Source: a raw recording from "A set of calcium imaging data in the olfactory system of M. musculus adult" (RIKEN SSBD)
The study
In vivo two-photon GCaMP imaging of sensory neurons, their terminals in olfactory bulb glomeruli, and mitral/tufted cells, comparing activity during nasal airflow (natural breathing, artificial sniffing or continuous flow) and during odors at several dilutions.

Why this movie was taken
It is one of a series on benzaldehyde/ethyl hexanoate mixtures under periodic or continuous airflow. Here the label reads 'BZehx' 1:10000 (proportions unknown) with continuous airflow instead of sniff pulses (inferred); the odor itself may be pulsed. The target is mitral/tufted cells, inferred to be dendrites in glomeruli; no structure is labelled. GCaMP (variant unrecorded) brightens as calcium rises. Both panels show the same 509 x 24 µm strip, 0.66 µm per pixel. Top: fluorescence, gray, lightly smoothed. Bottom: dF/F against the mean of 41-46 s, blurred 4 µm: black no change, red +30%, yellow +80%, white +150% or more, blue -25%, cyan -50%. There are 188 frames, 0.106 s apart, each the mean of 3 scans, from 41.0 to 60.8 s of a 315 s recording. Stimulus times are unrecorded; the first of six presentations is inferred at about 48 s from other trials. No motion or bleaching correction, so drift can mimic signal. It was not chosen for its content and may be uneventful.

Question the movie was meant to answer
Does fluorescence change along the strip around the inferred odor time under continuous airflow, and if so where, when and in which direction?

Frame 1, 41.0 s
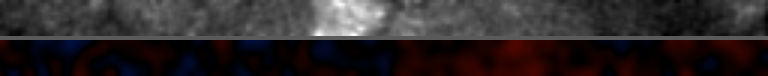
The strip crosses the olfactory bulb, where mitral and tufted cells probably contribute the GCaMP signal through their dendrites. In the mouse generally, axons of sensory neurons sharing one odorant receptor converge on a glomerulus and release glutamate onto the apical tufts of these output cells. Depolarisation and spiking let calcium into the tufts, while periglomerular and other interneurons restrain them, so an odor can raise or lower calcium depending on the glomerulus. Airflow matters because sniffing delivers odor in pulses and also activates some sensory neurons mechanically; continuous flow should remove that rhythm, and the experiment asks how the output cells then respond to the benzaldehyde/ethyl hexanoate mixture.

At present the cells appear to be at rest, before the inferred odor onset near 48 s. One patch roughly 50 µm wide has much stronger resting fluorescence than its neighbours, perhaps a densely labelled tuft or one with high tonic calcium; brightness alone cannot separate these. Its dF/F is close to zero, so it is bright but not newly active. A weak, broad rise beside it, well below 30%, could be spontaneous activity or slight tissue drift, and this moment falls within the baseline window itself.

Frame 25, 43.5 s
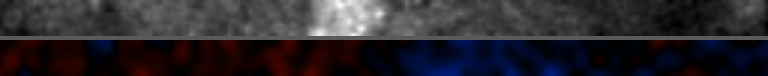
The output cells are still at rest, and most of the strip holds its calcium steady to within about 5-10%. The broad weak rise beside the bright patch was gone within half a second, and the same tissue now sits about 5% below baseline, so it was not the start of a response.

The least quiet cells lie in a roughly 70 µm stretch at one end of the strip. It sat about 9% below baseline from 41.9 to 42.3 s, rose together to about 10% above it at 42.8-42.9 s, and was low again by 43.3 s. The bright patch also rose as a unit, by 5-10%, for two frames around 42.3 s. Because the fluorescence pattern barely moves sideways, lateral drift is a poor explanation, although small depth shifts or scan noise could contribute. Shared domains would fit spontaneous activity within glomeruli: in slices, external tufted cells fire spontaneous bursts and may be weakly coupled electrically (PMC8664379). That link is a guess here, and these swings set the background an odor response must exceed.

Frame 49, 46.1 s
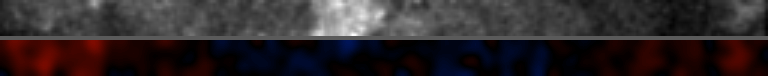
The output cells are still in their resting state, but one stretch fluctuates more strongly than the rest. About 70 µm of tissue at one end of the strip, roughly the width of a small glomerulus, rose by about 12% at 43.8 s, fell together to about 10% below baseline at 44.4 s, was up by about 12% again at 44.7 s, returned near zero by 45.2 s, and is up now by about 9%. Each rise takes only 0.2-0.3 s, and the swing stops at a fairly sharp border while adjoining tissue barely changes, which strengthens the idea that dendrites there share a common drive.

Spontaneous bursting of tufted cells, coupled within a glomerulus, could probably produce this, as could residual sensory input. The small bright structure at the border stays in place, so lateral drift is unlikely; depth movement is not excluded in such dim tissue. The densely fluorescent patch stays near baseline. With odor inferred only at about 48 s, the present rise is better read as ongoing fluctuation than as a response.

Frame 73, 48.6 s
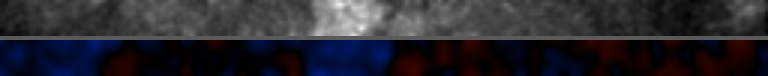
The output cells show no clear odor response yet, about half a second after the inferred onset; the same weak fluctuations continue. The end stretch stayed up until 46.5 s, dropped about 7% below baseline by 46.9 s, rose by about 6% at 47.2 s and is slightly low again. As it fell, the densely fluorescent patch also dipped while tissue beyond it rose broadly, by 7-9%; that rise had vanished by 47.4 s. The patch's present dip of about 7% resembles those at 46.9 and 47.8 s, so it is not evidence of odor-driven inhibition.

Spontaneous bursting within glomeruli and slight movement through the focal plane both remain possible. Opposite changes in neighbouring domains, reversing in about 0.4 s, could come from tilting tissue. However, the cells just past the end stretch's border stay within about 5% of baseline while it swings, the pattern does not shift sideways, and the small structure at the border brightens and fades in step with the rest of the stretch, as dendrites of one glomerulus would. A real response would have to exceed or outlast these swings.

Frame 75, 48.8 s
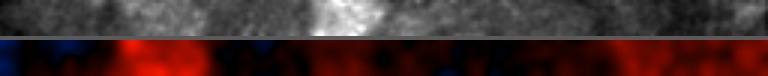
The output cells are probably beginning to respond to the odor, and the response is local. A domain about 60 µm wide, next to the fluctuating end stretch, was near baseline at 48.7 s and rose across its whole width to roughly 20-30% within one frame, about 0.1 s. Its edges are sharp and the tissue between it and the densely fluorescent patch stays near zero, as expected if tufts in one glomerulus were depolarised together by sensory axons sharing a receptor.

A broader stretch at the opposite end is also up, more weakly, and the dense patch has swung from its dip to slightly above baseline. The dense patch's change is no larger than its earlier swings; the broader stretch is dim and its rise is less certain.

The domain's rise is stronger than earlier fluctuations, and raw fluorescence brightens without the pattern shifting sideways. Depth movement is less likely but not excluded: a single frame cannot show persistence, and the inferred onset fits only loosely.

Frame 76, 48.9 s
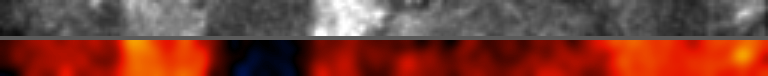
The output cells are now responding more strongly and in more places, which supports an odor response. The domain that rose at 48.8 s has roughly doubled its change in 0.1 s, to about 40-45% on average, well above any earlier fluctuation. The roughly 100 µm stretch at the opposite end, whose rise I called uncertain, has climbed to about 35-40%, and a small structure within it reaches about 50%. Such a steep rise probably reflects tufts depolarised by sensory input and firing together, with GCaMP still integrating the calcium influx.

The roughly 55 µm of tissue between the first domain and the dense patch stays at or just below baseline, with a sharp border. Nearby cells are therefore not sharing the drive, as expected of separate glomeruli; its slight dip is too small to call inhibition. The fluctuating end stretch and the dense patch rise more weakly, to about 15-20%, perhaps through later or weaker input, out-of-focus light or depth movement. Persistence remains the test.

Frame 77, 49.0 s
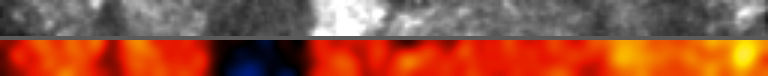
The response is spreading to more output cells, with different domains rising at different times. The domain that led has stopped climbing and has slipped slightly, to just under 40%, while the end stretch beside it has caught up. A narrow, darker, less responsive gap separates the two, as cell-body-rich tissue between glomeruli might, so they are probably distinct glomeruli recruited about 0.1 s apart. The dense patch and the roughly 140 µm beyond it have jumped to about 30-35%, and the far end averages 55-60%, with one small structure near 75%. Such delays could reflect differing receptor affinity or local inhibition; odor concentration may still be rising in the nose.

The silent domain stays at baseline, with one spot perhaps 10% below. That exception argues against uniform movement or illumination change and fits weak sensory drive or interneuron inhibition, though the dip is too small to establish inhibition. Out-of-focus light now seems a poor explanation for the dense patch, since so bright a structure gained about a third.

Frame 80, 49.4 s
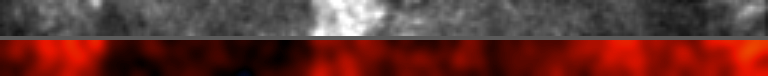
The output cells are losing calcium again, and the domains decline in different order, so this was a brief burst. The domain that rose first also fell first, from about 40% to near 5% in roughly 0.4 s. The end stretch beside it climbed to nearly 50% at 49.2 s before falling to about 20%; the two therefore peaked about 0.2 s apart, strengthening the case for separate glomeruli. Tissue beyond the dense patch also peaked near 49.2 s, at about 40%, then dropped to 10-15%, while the far end, which reached about 60%, remains highest at about 25%.

Firing has probably stopped or slowed, letting pumps and exchangers clear calcium from the tufts. Feedback from periglomerular cells, receptor adaptation or a short odor pulse could each end it. The silent domain never joined in, and its slight dip has faded.

Persistence is only partly met: the first domain, end stretch and far end stayed above half their peaks for just 0.35-0.4 s. So rapid a fall requires a fast GCaMP, but staggered peaks and tissue that brightens and fades in place favour calcium over depth movement.

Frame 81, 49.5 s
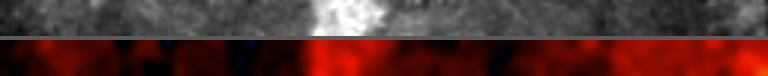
The output cells are still losing calcium over part of the strip, but cells in the densely fluorescent patch are regaining theirs. The end stretch fell from about 22% to 8% in 0.1 s, and the tissue just beyond the dense patch is down to 5-10%. The dense patch instead has climbed from about 15% at 49.3 s to nearly 25% across its width, stopping sharply at the silent domain. The far end stays up at about 20%, its decline slowing.

This fits glomeruli with separate time courses: some tufts have probably stopped firing, while others still receive sensory input or escape local inhibition. The dense patch's gain now spans two frames and is opposite to the end stretch, whereas at 46.9 s the two dipped together.

The end stretch more than halved within 0.1 s, which is steep, but the first domain and the tissue beyond the dense patch each roughly halved as quickly between 49.2 and 49.4 s. Calcium clearance seen elsewhere in the strip therefore explains it without depth movement.

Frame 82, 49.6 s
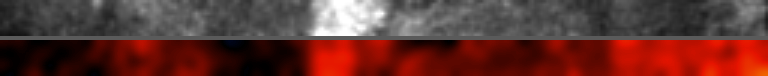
The output cells are settling into a split state: calcium is back near baseline in the end stretch but still raised in the dense patch and the far end. The end stretch has gone from roughly 8% to 3%, so its burst, which peaked near 49.2 s, was over in about half a second. The far end has turned up slightly, from about 20% to 25-28%, roughly 0.8 s after it rose, so its cells are probably firing again or still on sensory input.

The dense patch has kept its gain, most strongly in the half bordering the silent domain, at nearly 30%; the other half is at about 20%. Different tufts within one glomerulus could do this, as could a slight depth shift. The first domain has risen from about 4% to 13% in 0.1 s, more than twice its largest pre-odor swing, and tissue beyond the dense patch from about 6-9% to 12%. Both could be the start of renewed firing, although one frame cannot settle it.

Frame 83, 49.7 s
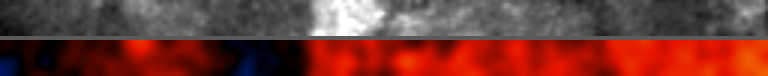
The output cells are gaining calcium a second time, in the same domains that responded before. The roughly 140 µm beyond the dense patch rose from about 12% to 25% in 0.1 s, with its raw fluorescence brightening too. The far end has reached 30-35%, and the dense patch holds about 25%. The first domain, already rising at 49.6 s, averages about 18% with one spot near 30%, while the end stretch has only begun, going from 3% to 9%. As in the first wave, the first domain is ahead and the end stretch behind. The silent domain again stays at baseline, apart from one spot about 8% below it.

A second volley of sensory input would drive the same glomeruli in much the same order, about 0.6-0.7 s after the first. Residual breathing could pace it despite continuous flow, as could pulsed odor delivery; release from local inhibition is another possibility. Breathing also moves tissue, but a rise that repeats the first wave's map and skips the same silent domain is better explained by firing.

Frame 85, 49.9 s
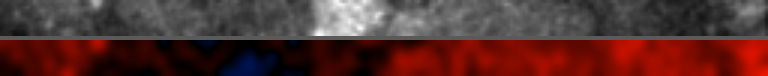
The output cells are losing calcium again, so the second wave was brief and, like the first, staggered. The dense patch fell first, from about 25% to 15% in 0.1 s and then to near 5%, its raw fluorescence dimming too, and the first domain went from about 18% to 11% and then 3%. The tissue beyond the dense patch held about 27% for that first step before slipping to about 15%, and the far end has come down to about 20%. A lag across that border fits separate glomeruli whose firing stops at different times, perhaps through local inhibition or fading input.

The end stretch peaked last, at about 12% near 49.8 s, and is now about 10%. It lagged the first domain by nearly 0.2 s, as it did in the first wave, so it was probably taking part in the second wave late and weakly. The small structure at its border brightened together with the rest of the stretch, as it did at 49.0-49.2 s; calcium in its dendrites explains that without requiring movement, although a small depth shift is not excluded at this size.

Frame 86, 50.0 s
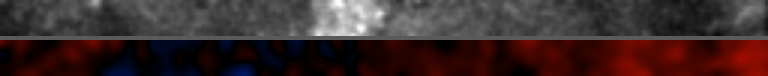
Most output cells have now returned close to resting calcium, leaving the far end as the only domain clearly raised. The tissue just beyond the dense patch fell from about 15% to 5-7% in 0.1 s, with its raw fluorescence dimming too, so the second wave ended there 0.1-0.2 s after it ended in the dense patch. The far end has slipped to 12-13%. This order, dense patch, then its neighbour, then far end, probably reflects glomeruli whose firing stops at different times as input fades or local inhibition builds.

The end stretch is down to about 5%, closing its late, weak share of the second wave. The first and silent domains are back within about 1% of baseline on average, with only small spots below it, so there is no sign of suppression there yet. Because nearly everything fell together this time, fading sensory input is the simplest cause, though a small depth shift may have steepened the decline.

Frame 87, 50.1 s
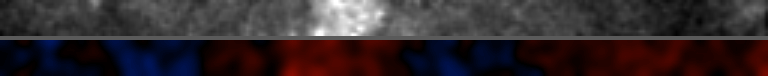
The output cells' main response is probably over: even the far end, raised for about 1.2 s through two peaks, has fallen from 12-13% to 4-7%, within the range of pre-odor swings. Its tufts have probably stopped firing, with remaining calcium being cleared, so its signal is better described as two merged transients than as a sustained response.

The other domains differ only slightly. The first domain is now about 4% below baseline across nearly its whole width, with a sharp edge at the silent domain. Because it responded first, inhibition after its burst is plausible, but one frame of so small a dip does not establish it. The tissue just beyond the dense patch is back at baseline, about 2% below it on the near side and 2% above on the far side. The dense patch rebounds to about 8%, and the silent domain rises to about 5%. Such small changes resemble the pre-odor swings, through spontaneous activity or tissue movement.

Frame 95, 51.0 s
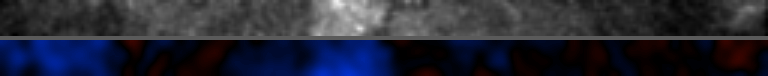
The output cells have not resumed the odor response; what now stands out is calcium below baseline in the dense patch. It fell from about 5% above baseline at 50.2 s to 10% below at 50.4 s, eased almost to zero by 50.7 s, and has dropped again to about 12% below across its width, with raw fluorescence dimming too. If its tufts had tonic calcium at rest, inhibition by periglomerular or granule cells after the burst, or lost excitatory drive, could lower it. These are its deepest dips so far, though each is brief and dips of 7-8% occurred before the odor.

The first domain stayed 3-6% below baseline from 50.1 to 50.7 s, then recovered by 51.0 s, so brief suppression after its burst is plausible there too. The end stretch rose to about 12% at 50.5 s and is now about 10% below baseline, its border structure brightening and fading with it. That rise reached no other domain and is the size of its pre-odor swings, so spontaneous firing of its own tufts is a likely cause, with movement not excluded. The far end shows no renewed firing.

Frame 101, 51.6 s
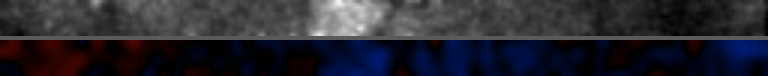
The output cells still show no renewed odor response, but calcium in the dense patch is recovering from a deeper dip. It stayed 11-13% below baseline from 51.0 to 51.3 s and has eased to about 4-7%, with the half bordering the silent domain nearer baseline. This stretch of low calcium lasted about 0.4 s while the end stretch climbed through its full range, so it does not simply follow that motion. Tufts with tonic activity coming out of post-burst inhibition, or regaining excitatory drive, could explain this; depth drift remains possible.

The end stretch went from about -10% at 51.0 s to +16% at 51.4 s, its largest rise outside the odor response, then back to about 4%. Its border structure reappeared during the climb. The rise took about 0.3 s, filled the stretch and stopped at its border, and the first domain beside it stayed within about 3%, so a spontaneous burst of that glomerulus's tufted cells is the likelier cause. The far end slipped about 4% below baseline at the same time, which leaves some room for tissue tilt.

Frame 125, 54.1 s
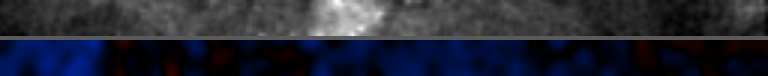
The output cells remain without a renewed odor response, and the dense patch's recovery has not continued. It fell to about 10-12% below baseline at 52.0-52.3 s and again at 53.1-53.2 s, touched baseline at 53.4 s and is now about 5% low. Its average since the burst is about 6-7% below rest, more than in the first domain or the tissue beyond it. That could be lasting inhibition or lost excitatory drive in tonically active tufts; slow depth drift could produce much the same, while uniform bleaching would not spare the neighbours.

The end stretch dipped to -10% at 52.2 s, rose briefly by 4% at 52.6 s, fell again, jumped to about +10% by 53.6-53.7 s, and is back near -9%. Its border structure and internal bright spots brightened in place with it, as they did when the stretch responded at 49 s, which fits recurrent spontaneous firing at least as well as movement through focus. The tissue beyond the dense patch rose by about 5% at 53.7-53.9 s, then lost it, a change no larger than before the odor.

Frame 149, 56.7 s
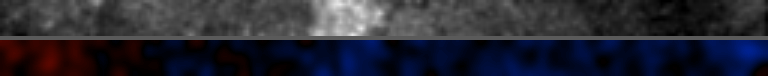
The output cells still show no renewed odor response, but the dense patch stays below its resting calcium on average, now for about 6 s. It is 9-11% low at 54.6 and 56.2 s, about 6% low now, and reaches baseline only briefly near 54.2 and 55.5 s. These changes do not follow the end stretch, which is up at 54.8 and 56.6 s and down at 54.1 and 56.0 s. Tissue just beyond the patch's sharp border rose 3-6% above baseline at 55.4-55.7 s and the first domain holds near zero, so uniform bleaching is unlikely. Prolonged inhibition, or lost drive to tonically active tufts, remains possible, as does slow depth drift that affects so bright a structure most.

The end stretch alternates between about -9% and +5 to +9%, its border structure clearest when it is up. The far end tends to move the opposite way, but weakly, by a few percent and not throughout. Local spontaneous bursting can explain most of the end stretch's swings; the faint counter-movement leaves room for some breathing-linked tilt.

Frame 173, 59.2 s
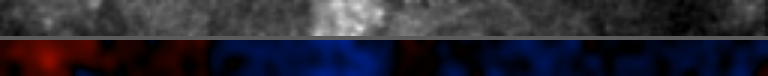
The output cells still show no renewed odor response, and the dense patch's calcium deficit is now interrupted more often. Its fluorescence returned to about 2% above baseline at 57.5 s, fell to -11% by 57.7 s, rose to +4% at 58.2 s, fell to -10% by 58.4 s, recovered to near zero at 58.7 s and is now about 9% low. Its average over these seconds is still 4-5% below rest, so a weak lasting suppression with intermittent release would fit, as would tonically active tufts firing in bursts from a lower level. Depth movement could also contribute.

Tissue beyond the patch moves by only a few percent, and not consistently against it: it is low at 57.5 and 58.8 s, near baseline at 57.9 s and barely raised at 58.4 s. The patch's bright spots brighten in place, so lateral drift is not the cause.

The end stretch reached about 9% at 59.0 s and is near 8%, with its border structure visible again. The first domain rose about 5%, and the rise stops at the silent domain. That border is consistent with separate glomeruli, but this single rise is no larger than its earlier swings.

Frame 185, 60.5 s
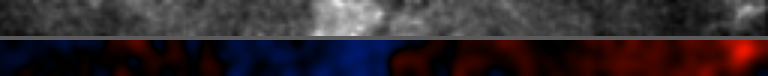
The output cells end the record much as they rested before the odor, with no renewed response as large as the first. The far end has gone from about 6% below baseline to 8-12% above it in about 0.2 s, and its bright structure has gained nearly 20% relative to rest. This is its largest change since the odor response; it fills the whole stretch, fades out toward the dense patch, and is strongest in the structure that responded most at 49 s. A spontaneous or weakly driven burst of its tufts is therefore a good explanation, although movement into focus is not excluded.

The end stretch completed another cycle, to about -11% by 59.8 s, up to 10% by 60.2 s and now near zero. At its low point the first domain rose about 5% across a sharp border, although both had been raised at 59.0-59.2 s. They are therefore not rigidly coupled, which fits separate glomeruli or changing tilt. The dense patch recovered to baseline at 59.6-59.9 s, fell to about -12% at 60.2 s and is now about 7% low.

The transient, staggered rises at 48.8-50 s remain the best evidence for an odor response.

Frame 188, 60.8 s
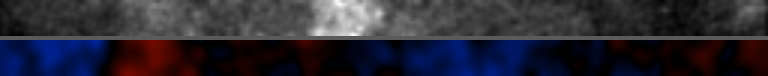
The output cells end the record without a renewed odor response, as the far end's rise proves brief. Its bright structure held near 18% until 60.6 s, was at 12% by 60.7 s and is now close to baseline, while the rest of the far end faded with it over the same 0.2 s. A rise and fall within about half a second matches the calcium transients seen here at 49 s, so a short local burst is likely; a structure entering and leaving focus could look similar.

The end stretch fell to about -9% while the first domain rose to about 7% over three frames, repeating their opposition at 59.8 s across the same sharp border. Separate glomeruli could alternate like this, but so could tissue tilting with breathing, and at 59.0-59.2 s the two rose together. The dense patch returned to baseline as the tissue beyond it dropped by 4-7%, so any suppression there is intermittent by now.

Because these swings, averaged over a domain, stay within about 16%, the larger, staggered rises of 48.8-50 s, which reached 30-60% in several domains, stand out clearly as a transient excitation, though its link to the odor rests on an inferred onset.

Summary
Mitral and tufted cells, the bulb's output neurons, probably supply this signal through dendrites in several glomeruli. In the mouse generally, sensory axons sharing a receptor excite one glomerulus's tufts, calcium enters as they fire, and interneurons restrain them. From 41.0 to 48.7 s the cells rested, with domain-wide swings of about 12% or less, largest in one end stretch. At 48.8 s one domain about 60 µm wide rose across its width, reaching about 43% at 48.9 s as the far end climbed too. The neighbouring end stretch, the densely fluorescent patch and tissue beyond it followed, peaking at 30-60% by 49.0-49.2 s, while a silent domain about 55 µm wide never rose with them. Calcium fell by about 49.4 s, then all the responding domains rose again, more weakly (12-33%), peaking at 49.6-49.8 s; the far end returned last, by 50.1 s. Afterwards the dense patch ran on average about 5-6% below rest, with brief returns, and the end stretch kept making small transients.

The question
The movie answers most of it. Fluorescence rose around the inferred odor time in every domain except the silent one, and the rises (30-60% on average at peak) far exceeded every other swing in this record. The frames at 48.8-49.2 s show the staggered onset, 49.4-49.5 s the decline, and 49.6-50.1 s the second rise and its end. Decreases were small: the dense patch dipped repeatedly to 10-13% below rest after 50.3 s. Two companion recordings of the same field under periodic airflow show the same domains rising at the same times, again with two peaks, and the same dense patch falling by about 6-8% on average afterwards. That makes a stimulus-locked excitation, and some suppression of the dense patch, much more credible than chance, although repeated drift is not fully excluded. Under periodic flow most domains fluctuate with the 0.6 s sniff before odor; that rhythm is missing here, as expected of continuous flow, and the rise beyond the dense patch is smaller (about 40% against 65-77%). Odor timing is still inferred and there is no odor-free trial, so the odor itself is not proven as the cause.

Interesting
1. The silent domain stayed at baseline between responding neighbours in both waves (48.9 s, 49.7 s), and had no sustained rise in the companion recordings, where it followed the sniff rhythm instead. Its glomerulus may lack a receptor for this mixture, or interneurons may hold it down. I am confident it did not respond here, but unsure why. Single odors at several dilutions, with sensory-terminal imaging and local GABA blockade, would separate these.

2. The responding domains fired twice, about 0.55-0.7 s apart. The first domain peaked 0.1-0.2 s before the tissue beyond the dense patch and up to 0.2 s before the end stretch, which was last both times; the companions show this order too. Receptor affinity or local inhibition could set the stagger. The second wave needs a repeated drive, such as pulsed odor or residual breathing, since sniff pulses should be absent. I am confident in both waves, less so in their cause. Recorded odor, airflow and respiration would test it.

3. The end stretch made recurrent rises of 5-16% before and after the response (43.8 s, 51.4 s), taking 0.2-0.3 s to rise and somewhat longer to fall, with a spatial pattern like its odor response and almost no change in its neighbours. Spontaneous bursting of one glomerulus's tufted cells, known from slices (PMC8664379), is likelier than movement. A weak opposite swing in the far end means some breathing-linked tilt cannot be ruled out, so confidence is moderate. A calcium-insensitive red marker with volumetric imaging would decide.

